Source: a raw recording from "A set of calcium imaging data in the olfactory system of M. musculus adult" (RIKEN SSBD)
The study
The authors use in vivo two-photon GCaMP imaging in adult mice to record sensory neurons, their axon terminals in glomeruli, and mitral/tufted cells, comparing activity during nasal airflow and during odors at several dilutions.

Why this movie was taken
It is one recording of many, in a series with periodic and continuous airflow trials. It shows olfactory bulb mitral/tufted cells (dendrites in glomeruli, inferred); GCaMP variant not recorded. Odor is octylamine 1:100 and airflow is periodic, one artificial sniff per 0.6 s (both inferred from labels, the airflow also from the series' signals). Odor onset, about 54 s, is inferred from signals in sampled trials; offset is not given. Both panels show the same 509 x 24 µm strip, 0.66 µm per pixel (enlarged 3x). Top: fluorescence in gray, lightly smoothed. Bottom: dF/F against the mean of 47-52 s (4 µm blur, detector offset not subtracted): black no change, red +30%, yellow +80%, white +150% or more, blue -25%, cyan -50%. 207 frames, 0.106 s apart, each the mean of 3 scans, cover 47.0 to 68.8 s of a 76 s recording. No motion or bleaching correction, so movement can mimic signal.

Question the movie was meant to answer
Does fluorescence in the strip change with periodic airflow or around the inferred odor time, and if so where, when and in which direction?

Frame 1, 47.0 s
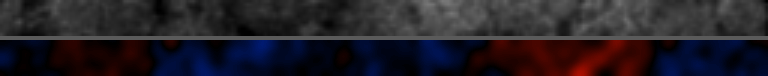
The strip probably crosses several glomeruli, the neuropil balls of the olfactory bulb where mitral and tufted cells spread their tuft dendrites; the patchy GCaMP texture, without clear cell bodies, fits dendrites. Normally, sensory axons carrying one odorant receptor type converge on each glomerulus and release glutamate onto these tufts. The cells depolarise, calcium enters, and GCaMP brightens, while periglomerular and other interneurons restrain them. Some sensory neurons also respond to airflow; in rodents, airflow drives their axons in about half of glomeruli [PMC13116878]. Each artificial sniff, one per 0.6 s, can therefore drive glomeruli before any odor. The experiment asks how octylamine, an amine expected at about 54 s, alters that rhythm: it may excite some glomeruli and suppress others.

The bulb is now in its pre-odor state, but its glomeruli are not uniform. Calcium signal stands modestly above the baseline mean along a stretch roughly 110 µm wide, with a weaker rise in a domain of about 70 µm, while most of the tissue between and beside them, including the close-up, sits slightly below. Adult mouse glomeruli have a median effective diameter near 78 µm [PMC12686850], so the smaller domain could be one glomerulus and the larger stretch may include more than one. They may be at a high phase of airflow-driven activity. One frame cannot separate that from spontaneous activity, noise or movement; the coming sniffs should show whether they pulse.

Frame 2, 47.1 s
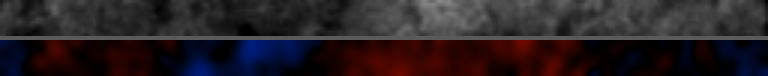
One domain, roughly 90-100 µm wide, gains calcium signal as a block, as expected if sniff-driven glutamate reaches one glomerulus. It lies beside the stronger stretch of the previous frame and climbs from about 3% below baseline to 8% above. In recordings of this strip with steady airflow its frame-to-frame scatter is only about 2%, so this step exceeds noise. The stronger stretch's far end meanwhile falls back to baseline, but scatter there is about 6%, so that fall carries little weight. The weaker domain stays slightly raised, and the tissue next to it stays low.

The interval covers about one-sixth of the 0.6 s sniff cycle, so a glomerulus entering the active part of its airflow phase could produce this; mitral and tufted cells elsewhere prefer different sniff phases [PMC7378796]. Lateral tissue displacement is about half a micrometre or less, enough to change regional brightness by only one or two percent; a small focus change is not excluded. The domain boundaries remain provisional until the pattern repeats every sixth frame or so.

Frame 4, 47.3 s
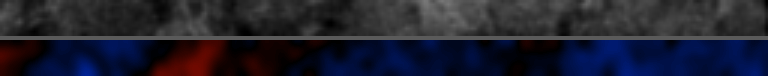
One glomerulus-sized domain now loses the calcium signal it gained, as tufts would when sniff-driven glutamate wanes and calcium is cleared. It holds at about 8% above baseline for the first tenth of a second, then drops to about 5% below. Most other tissue drifts down a few percent, which is within its usual scatter. Near the other end, a patch about 45 µm wide climbs in two steps from 4% below baseline to 9% above, and its dendritic texture brightens too, so the strip is not rising and falling together.

The patch could be driven at a later airflow phase, although its small rise may also be spontaneous. The drop is only about 13% of resting fluorescence, which could reflect partial clearance rather than loss of a large transient, so a movement explanation is not required by its speed. Lateral displacement stays near half a micrometre or less, too small to produce it. Both raised regions of the first frame have fallen to or below baseline, so they were transient.

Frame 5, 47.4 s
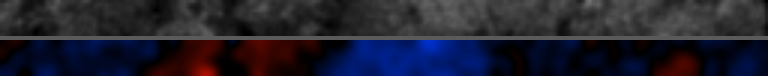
Calcium signal keeps falling in one glomerulus while its neighbours hold or rise slightly, so these tufts are not sharing one common phase. A domain about 110 µm wide, within the broad region that was raised earlier, sinks from about 5% to 12% below baseline, and its dendritic texture dims too. Beside it, the patch that brightened last time stays modestly up, and about 55 µm of adjoining tissue becomes slightly more raised. Farther along, the previously low tissue drifts back toward baseline, with one small raised spot; these neighbouring changes are close to the usual scatter.

The decline now spans two frames, which fits calcium clearance between sniffs, perhaps sharpened by periglomerular inhibition. Opposite changes in neighbours argue against a uniform brightness change, and lateral tissue displacement is too small to explain the domain's fall, although a local focus change is not measured. Less than one sniff cycle has passed, so airflow locking remains untested.

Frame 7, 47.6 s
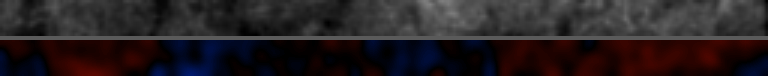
The tufts that were losing calcium now recover, while tissue on both sides rises, which could be the next artificial sniff arriving. The depressed domain, about 110 µm wide, eases from about 12% below baseline and returns nearly to baseline over 0.2 s. On its far side, a stretch at least 160 µm wide, probably spanning more than one glomerulus, goes from baseline to modestly raised within a tenth of a second, then holds at a slightly lower level. Toward the other end, about 80 µm of previously low tissue climbs more gradually.

Fresh sensory glutamate release could drive these rises, and a one-frame onset is plausible for GCaMP. The patch that was raised at 47.4 s falls to slightly below baseline over the same two frames, which could be a different airflow phase or spontaneous fluctuation. Lateral displacement of a few tenths of a micrometre is too small to cause these changes. The low domain's quick recovery shows only a brief dip, so it gives no specific support for the inhibition I suggested. About one sniff period has now passed; locking still needs repeats.

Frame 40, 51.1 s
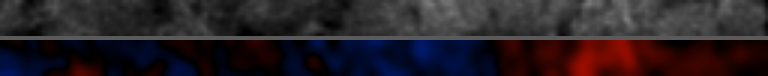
Before any odor, the artificial sniffs are already driving at least two glomeruli. A middle domain about 110 µm wide rises and falls once per 0.6 s sniff throughout this interval, with crests about 8-11% above baseline and troughs about 11% below. A second domain, about 70 µm wide toward one end, repeats the same rhythm at roughly half that size and crests about 0.1 s earlier. No lasting shift in resting calcium is evident.

Airflow-sensitive sensory neurons releasing glutamate in pulses would produce this, with the lag reflecting glomerulus-specific timing. The rhythm is absent from both domains in recordings of the same strip under steady airflow, so breathing, heartbeat and scanner noise cannot readily account for it. Lateral displacement is a few tenths of a micrometre, too small to create the swings. The coupling is selective: the 60 µm stretch beside the second domain follows weakly, and an oblique region near the other end shows no reliable rhythm. A patch beside that oblique region jumps to about +15% at 51.1 s; it has a weaker, less regular sniff component, so one jump there means little.

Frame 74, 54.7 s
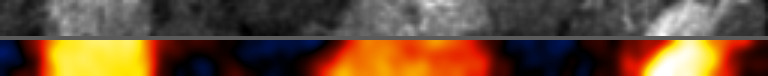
The odor has probably reached the nose: mitral/tufted tufts in three separate glomeruli are now strongly excited, far beyond the earlier fluctuations. All three were near or below baseline at 54.5 s. A domain about 70 µm wide toward one end leads, reaching roughly +45% at 54.6 s and about +90% now. An oblique domain about 50 µm wide near the other end starts faintly, then jumps to around +130-150%. The middle domain, about 110 µm wide, joins only now, at roughly +50%.

Receptors sensitive to octylamine probably drive glutamate release onto these tufts, with affinity and local inhibition shaping each glomerulus's delay and size. The first domain's lead over the middle one, about 0.1 s, resembles their lag under airflow alone, so part of the order may come from airflow timing. Tissue between them stays near baseline, without clear suppression. Tissue landmarks hold their positions, so movement cannot readily explain rises this large.

From 51 s until the odor response, airflow kept pacing the bulb: the middle glomerulus crested about once per sniff at +14-20%, somewhat higher than the +8-11% seen earlier. Its excitability or airflow drive had therefore increased modestly, and the odor arrived on an already active rhythm.

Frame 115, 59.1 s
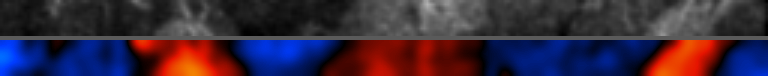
The octylamine response has changed from a shared burst into a sniff-paced, selective pattern. The middle glomerulus peaked near +130% at 54.9 s, then adapted over successive sniffs to crests of about +22-25%. The oblique one stayed above about +145% for the first second and now swings between about +35% and +78%, never emptying fully, so its calcium probably accumulates between sniffs. The first glomerulus to respond fell from about +90% to below baseline within 0.4 s; apart from a brief rebound at 56.1 s it stays there with only a small sniff ripple. Its neighbour, about 60 µm wide, joined at 54.9-55.0 s, one burst late, and pulses on every sniff since, growing from +35% to about +65% at its core.

Together these pulses show sniff-locked drive with glomerulus-specific timing and adaptation. Suppression is equally part of the response: within 0.5 s of onset the strip's end beyond the first glomerulus fell about 20% below baseline, and a 65 µm domain between the pulsing neighbour and the middle glomerulus settled near -15%. Lateral inhibition could do this, but so could reduced glutamate drive; in other bulbs, suppressed mitral/tufted calcium is usually matched by reduced glutamate signal [PMC8059884]. The middle glomerulus keeps its texture and no lateral drift appears there, so a strip-wide focus shift is unlikely.

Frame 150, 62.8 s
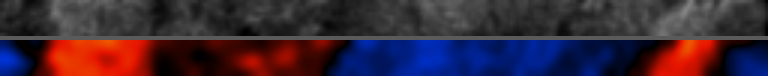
The sniff-paced odor response stops almost at once near 60.6 s, and a different set of glomeruli takes over. Octylamine was probably withdrawn then, about 6 s after onset; recordings of the same strip change at the same time under either airflow mode. The pulsing neighbour makes its last full pulse at 60.4 s, about +64%, and is about 11% below baseline by 61.0 s. The middle glomerulus misses its next rise, sinks to about -25% at 61.2 s and stays low. The oblique one loses calcium more slowly, still peaking near +40%.

As those glomeruli go quiet, the 65 µm domain that was suppressed during the odor begins pulsing at 61.2 s, once per sniff, reaching about +28% by 62.4 s; it is therefore probably a glomerulus itself. The first glomerulus to respond crosses baseline at about 61.8 s and climbs steadily to nearly +40%, without a clear sniff dip. The suppressed strip end starts to recover from about 61.3 s.

Release from inhibition and rebound could explain the new activity, while loss of drive or after-suppression could silence the middle tufts. Which operates is not visible. These recoveries rule out bleaching as the cause of the earlier dips, and their opposite directions argue against a strip-wide focus shift.

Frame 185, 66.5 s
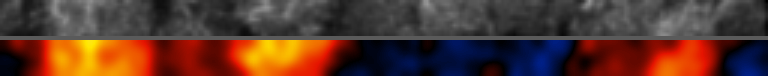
The bulb has settled into a post-burst state in which neighbouring glomeruli follow the same airflow differently. The 65 µm domain pulses more strongly with each few sniffs, its crests growing from about +34% at 63.0 s to +65% at 65.9 s, with troughs near +10-20%, so sniff-paced glutamate release probably drives it. The first-responding glomerulus peaked at about +65% near 64.6 s and has eased to roughly +45-55%, barely dipping. Slow GCaMP alone cannot explain that steadiness when a neighbour pulses so clearly, so its tufts are probably held in tonic depolarisation.

The middle glomerulus has partly recovered and pulses again: the whole domain swings from about -12% to +5%, cresting when the 65 µm glomerulus is lowest. One steady rhythm near 0.6 s fits both these crests and those before odor, when the 65 µm domain was not pulsing. Its own later airflow phase is therefore enough to explain the opposition; inhibition from the neighbour may add to it. The oblique glomerulus still peaks near +35-47%, but its troughs now reach about +8-10%, so its accumulated calcium is clearing. Tufts beside it, about 55 µm across, also pulse, reaching about +44% at 65.5 s.

Growth over several seconds makes brief release from inhibition less sufficient; lingering odor or lasting excitability changes remain possible.

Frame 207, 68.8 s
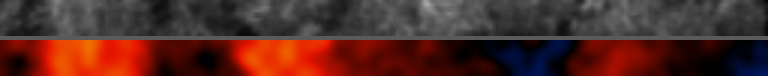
The late response is fading unevenly while sniff pacing persists. The oblique glomerulus, excited most strongly at onset, falls from crests near +50% at 66.6 s to about +25% at 68.4 s and dips just below baseline at 68.7 s, so its accumulated calcium has largely cleared. The first-responding glomerulus has eased from about +55% to roughly +35-45%, with only a small ripple, so its sustained drive is probably waning. The strip's end, suppressed during the odor response, now sits at or slightly above baseline.

The 65 µm glomerulus still pulses strongly and has stopped growing, with every crest at about +65-75% and troughs near +15-20%. The middle glomerulus reaches about -11% at those crests and about +9-12% at the troughs. The opposition repeats on every sniff, as two airflow phases would predict; inhibition could add to it. Beside the oblique glomerulus, tufts about 55 µm across crest at +42-49% on four successive sniffs, making them probably another airflow-following unit with its own phase.

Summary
Olfactory sensory axons excite mitral/tufted tufts inside glomeruli, while interneurons restrain them; GCaMP reports the resulting calcium. Before odor, each artificial sniff (about 0.6 s) drove the middle glomerulus by about ±11% and the first-responding one by about ±6%, the latter leading by 0.1 s. At 54.6-54.7 s octylamine probably arrived: three glomeruli were strongly excited, the oblique one beyond +150%, the middle one to about +130%. Within 0.5 s the strip's end and the 65 µm domain began to fall below baseline. The first responder dropped below baseline by 55.2 s, a neighbour pulsed and grew with each sniff, and the middle one adapted. Near 60.6 s these pulses stopped, probably at odor offset. The middle glomerulus then fell to about -25%; the 65 µm domain began pulsing at 61.2 s, and the first responder rose from 61.8 s to a tonic +65% by 64.6 s. The strip's end recovered to baseline by about 66 s. Late on, the 65 µm glomerulus pulsed at up to +75%, the middle one pulsed in opposition, and the oblique one largely cleared. Octylamine thus probably evoked a sequence of excitation, suppression and rebound-like activity specific to each glomerulus.

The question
The movie answers both parts. Airflow: fluorescence follows the periodic sniffs in the middle and first-responding glomeruli from the start, and in more glomeruli during and after odor. A second periodic recording of the strip repeats this, while two steady-airflow recordings lack the rhythm before and after odor, so ordinary breathing or heartbeat movement is not a sufficient cause. Lateral displacement before odor is about 0.3 µm, too small to matter; focus was not measured directly. Odor: fluorescence rises in three glomeruli from about 54.6 s and falls at the strip's end and in the 65 µm domain within half a second; a second change, at about 60.6 s, reverses much of this pattern. All four recordings show both transitions. Attributing them to octylamine onset and offset still rests on inferred timing, without a blank trial or valve trace.

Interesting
1. The first-responding glomerulus is excited for one sniff, suppressed, then tonically active after the pulses stop. In the two steady-airflow recordings it instead follows every odor pulse, while its neighbour pulses much less. Thus the airflow mode may decide which glomerulus keeps responding, so adaptation to octylamine alone looks insufficient; trial order is a confound. I am confident of the pattern, not of the cause. Interleaving airflow modes while imaging sensory axons would separate input from bulb circuitry.

2. The 65 µm glomerulus is suppressed during odor and then grows for seconds, pulsing with periodic airflow but raised without pulses in steady airflow. The after-activity thus does not need sniff pulses, yet they shape it. Rebound, lingering odor or lasting excitability are guesses. Varying odor duration and stopping airflow after offset would distinguish them.

3. The middle glomerulus crests when the 65 µm one is lowest, on every late sniff. Its crests keep one rhythm from before odor, when the other was not pulsing, so separate airflow phases suffice; inhibition may add. Confidence is moderate. Silencing the 65 µm glomerulus optogenetically should leave the rhythm intact if phase is the cause.

4. Suppression at the strip's end and in the 65 µm domain starts almost with excitation. Lateral inhibition is one explanation, but elsewhere suppressed mitral/tufted calcium mostly accompanies reduced glutamate signal [PMC8059884]. Imaging glutamate and calcium together, with GABA receptors blocked locally, would test it.

